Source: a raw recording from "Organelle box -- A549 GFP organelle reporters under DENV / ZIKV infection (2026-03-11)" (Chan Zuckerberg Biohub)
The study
Live A549 human lung adenocarcinoma cells, each well carrying one GFP-tagged organelle marker, were imaged in 3D every 6 h on a spinning-disk confocal, in two uninfected wells, a Dengue-infected well and a Zika-infected well. The collection allows organelle markers and cell appearance to be compared across these conditions.

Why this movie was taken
It is one of 17 uninfected control fields for this marker (well B5); nobody chose it for what it shows. Left: GFP-tagged EDC4, a marker for P-bodies, as a maximum projection that may not span the cells' whole depth, reduced in size, gamma 0.7; the brightest parts can saturate. Right: label-free phase of the same field, one plane, reconstructed from brightfield. There is no nuclear, membrane or infection channel. Scale 0.353 µm per pixel. Only 4 frames, at 0, 6, 12 and 18 h after the first frame; cells can move, divide or detach unseen between them. Filming began a few hours after virus was added to the infected wells. Contrast is fixed; bleaching, drift and focus are not corrected.

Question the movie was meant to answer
Without virus, how do the EDC4 signal (level, distribution, any puncta) and the cells' number, shape and arrangement compare across the four time points?

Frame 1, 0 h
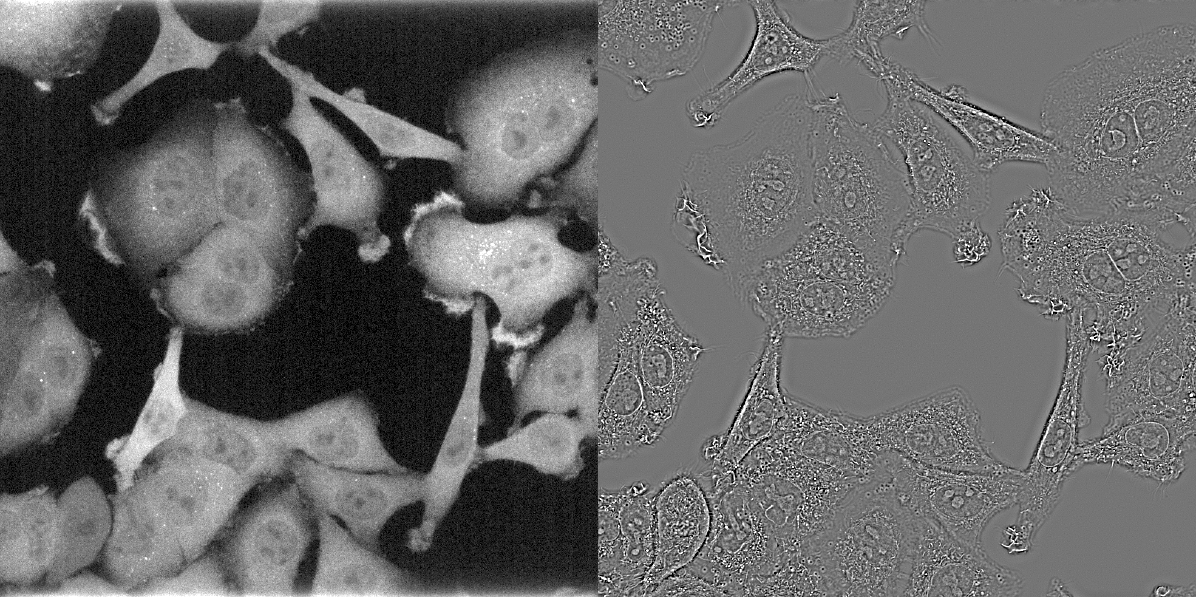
The A549 cells are carrying out baseline RNA turnover while spreading and crawling on the substrate at sub-confluent density. EDC4 is a scaffold that brings the decapping enzyme DCP2 together with its cofactor DCP1A [PMC11530239]. From other work, decapping exposes mRNA to 5′-to-3′ decay by XRN1, and these factors condense with untranslated mRNA into P-bodies. Most P-body components exchange with the soluble pool, while DCP2 is held more firmly [PMC3534667], and the bodies grow or shrink as translation and stress change. Flaviviruses are reported to disturb P-bodies, so these uninfected cells show how much EDC4 varies without virus.

At the start, most tagged EDC4 appears diffuse through the cytoplasm, with signal over the nuclei too and darker nucleoli within them. Small puncta, probably P-bodies, are sparse in many cells, but one bright cell gathers many beside its nuclei, so cells already differ in both level and condensation. That cell's bright margins match folded edges in phase, suggesting membrane ruffles where thicker cytoplasm holds more soluble EDC4, rather than P-bodies.

The cells range from broad, flat islands to spindle-shaped cells with long processes bridging open substrate. Ruffles and tapered tails suggest motility, and the gaps leave room for migration and growth. At the edge of the lower group one low-EDC4 cell has drawn up into a smooth, raised oval fringed with fine fibres, and no puncta stand out in it. It may be rounding up for mitosis, when P-bodies are known to disassemble [PMC3534667], though no chromosome marker can confirm that.

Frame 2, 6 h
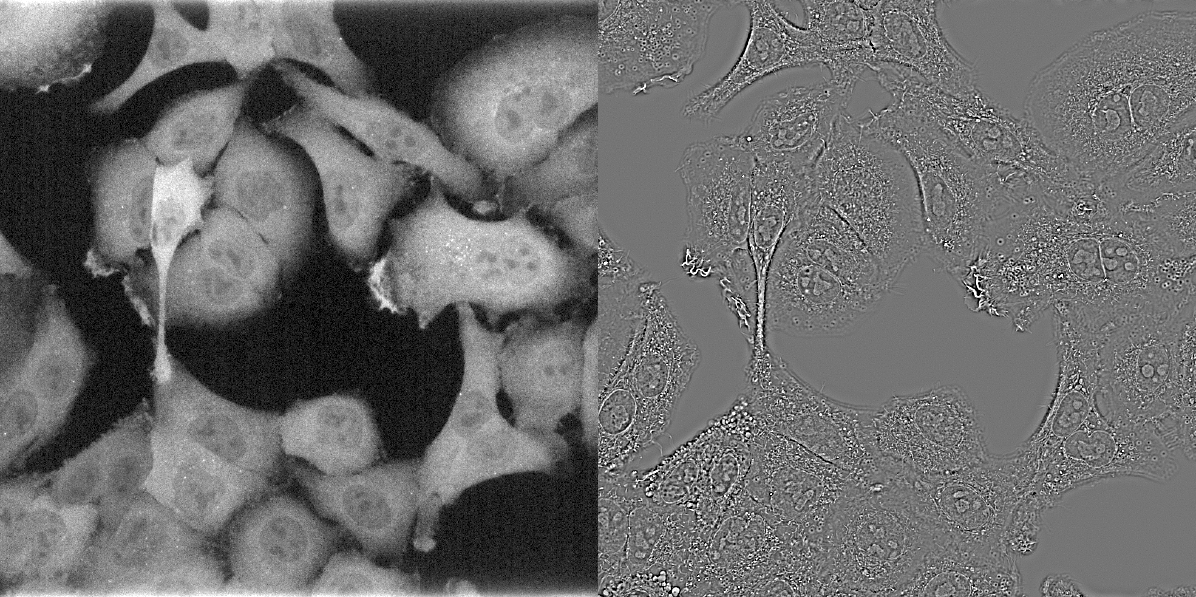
The cells have rearranged by crawling, while most EDC4 remains soluble. The bright spindle cell that touched the underside of the three-cell island is very probably the one now wedged among, or partly over, those cells, since its cytoplasmic EDC4 level is unchanged and unmatched nearby. Its nucleus has shifted about 68 µm, at least 11 µm/h, and a long, thin tail still reaches the lower group. The cell has stretched from about 60 to 80 µm because its front advanced some 65 µm and its rear only about 43 µm. This suggests that rear adhesions released more slowly than the front moved; in other migrating cells, actin drives the front and myosin contraction pulls in the rear.

The raised oval cell of the lower group has probably divided. Near its place lie two neighbouring nuclei in small cells with the same low EDC4 level and a blebbing margin, as daughters respreading after mitosis would look. The island also has an extra cell at its upper edge, either an arrival or a product of an unseen division. Its cell facing the central gap now has a nucleus without distinct nucleoli, which might mean entry into mitosis. On the other side of that gap, the neighbouring cell has lost its knobbed tail, and the bright punctate cell now ruffles mainly on the side facing the gap.

The punctate cell retains its cluster. In the island the brightest focus is no longer seen, but the remaining puncta are too few to show a trend, and a focus change could hide small ones. No general rise in condensation is evident.

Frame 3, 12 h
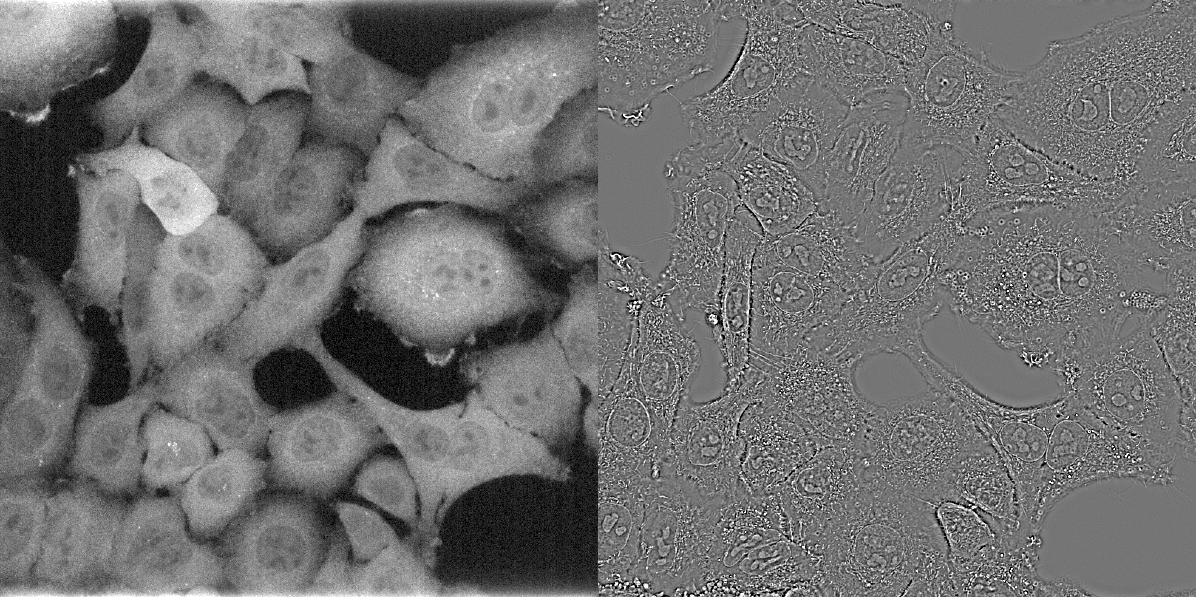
The cells have closed most of the central gap by spreading, crawling and probably dividing, cutting the cell-free area of the field by about half since 6 h. Where the island cell without distinct nucleoli lay, there are now two adjoining cells of similar low EDC4 level, each with clear nucleoli, so that cell has probably divided. In the lower group, two pairs of small, neighbouring cells may be daughters of other mitoses that fell between frames, though crowding or arrivals could also explain them.

The high-EDC4 spindle cell has released its trailing tail and become compact, with its body still near the upper island and a new process reaching outward. This supports delayed rear detachment. Below the bright punctate cell, the two cells that met there, one a spindle at the start, now lie so close that no border shows between their nuclei. The upward process has been replaced by a long one bordering the gap, reaching toward the central cells.

The bright punctate cell now ruffles mainly where it faces the remaining opening, so its protrusive side has probably turned as neighbours closed in. It keeps its P-body-like cluster beside the nuclei. One cell of the more central small pair carries bright puncta and its partner a few fainter ones; from other work, P-bodies that disperse in mitosis re-form late in cytokinesis [PMC3534667], so puncta would not rule out recent daughters. Elsewhere EDC4 stays mostly diffuse, so crowding has not brought widespread condensation.

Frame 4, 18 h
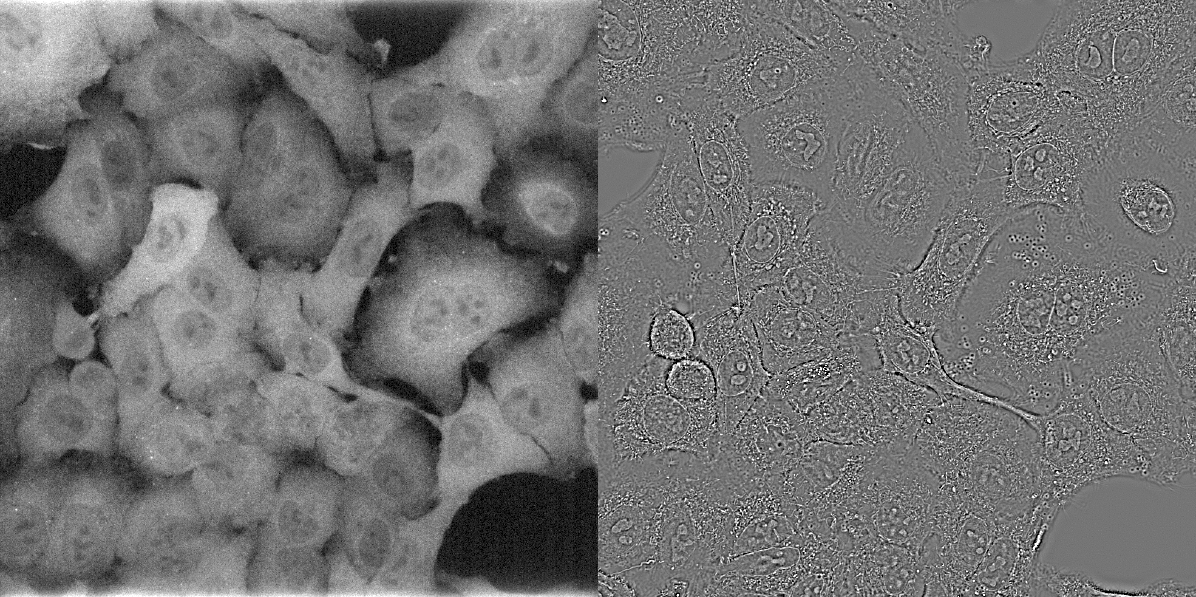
The A549 cells are becoming a nearly continuous sheet as they spread and crawl into the remaining central openings, halving the cell-free area again and leaving gaps mainly at the edges. One of the two nuclei in the close pair with the long gap-bordering process has probably moved about 53 µm up it, roughly 9 µm/h, leaving a thin tail to the other, which has hardly moved. This fits the two separate cells seen there at the start, with the process leading rather than trailing. A shorter move by a cell from the centre cannot be excluded.

The bright punctate cell has lost its ruffles and flattened into a broad, thin lamella. Its projected area has grown by about 30% and its mean EDC4 signal has fallen by about 25%, so their product is almost unchanged. Thinner cytoplasm could therefore explain its dimmer EDC4 without protein loss. Its puncta are fainter, but so is the cytoplasm around them, so thinning, focus or bleaching could account for much of the change. Some P-bodies may still have shrunk or dissolved as components returned to the soluble pool. A cell near the former position of the small punctate cell has only a few weaker puncta, but its identity is uncertain.

Beside the tip of the high-EDC4 cell's process lie two adjacent small, rounded cells, almost without puncta. They may be new daughters, but detaching cells remain possible. Across 18 h, crowding brought no general P-body increase.

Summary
A549 cells degrade mRNA partly by decapping. EDC4 scaffolds DCP2 and DCP1A; from other work, DCP1A and most other P-body components exchange with the cytosol, while DCP2 is held more firmly [PMC3534667]. Here most tagged EDC4 stayed diffuse for 18 h while the cells turned a broken culture into a nearly continuous sheet.

At 0 h, flat islands and spindle cells bordered wide gaps, and one ruffling cell with two nuclei held a cluster of puncta. A raised oval cell had probably divided by 6 h, when a high-EDC4 spindle cell had advanced about 68 µm onto or among the upper island, its tail still trailing. By 12 h the tail had released, an island cell had probably divided, spreading and crawling had closed most of the central gap, and pairs of small cells suggested more divisions. By 18 h only small central openings remained. The punctate cell had lost its ruffles and flattened, with fainter puncta. Its filled surroundings may have removed free edge to ruffle into, but the frames cannot show cause.

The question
Partly answered. All four frames show mostly diffuse EDC4, weaker over nucleoli, with large, lasting differences in level between cells. Typical cell signal falls by about 15% over 18 h. Three other uninfected fields dim too, by 5 to 22%, so bleaching or spreading is likelier than a change peculiar to these cells. Puncta are sparse and clearest in a few cells: in the binucleate-looking cell at all times but faintest at 18 h, and in one small lower cell at 12 h. No general increase appears. Cell number rises, from roughly 30 to over 40 visible nuclei, spindle shapes become fewer, and cell-free area falls from about 35% to 7% of the field; the central gap closes most from 6 to 12 h.

P-body counts and total EDC4 remain uncertain because projection depth, focus, bleaching and cell thickness affect them. Six-hour gaps hide divisions and arrivals, and one field cannot represent all controls: another uninfected field from this well has a cell packed with bright granules at 0 h and throughout.

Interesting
1. The punctate cell keeps two closely apposed nuclei in all four frames, as do a large cell at the upper right and the lowest cell of the island. They may be binucleate cells that stopped cycling or failed cytokinesis. Persistence is fairly certain; one shared cytoplasm is probable. A membrane marker, DNA stain and FUCCI reporter would test this.

2. The punctate cell's P-body-like cluster fades as the cell spreads, but its cytoplasm fades similarly. From 0 to 18 h its area rises about 70% while area times mean signal stays nearly constant, so thinning may explain much of the change. Adhesion or signalling might still alter mRNA storage. Frequent full-depth imaging with endogenous DCP1A staining, on micropatterns of different area, would separate condensation from geometry.

3. The high-EDC4 spindle cell moves onto or among the island, apparently dragging a long tail that later releases. Between 0 and 6 h its front gains about 20 µm on its rear, which suggests slow rear detachment; the movement is very probable, the mechanism a guess. Imaging every few minutes with paxillin and actin markers, with and without ROCK inhibition, would test it, and z-stacks would show whether it climbed over its neighbours.

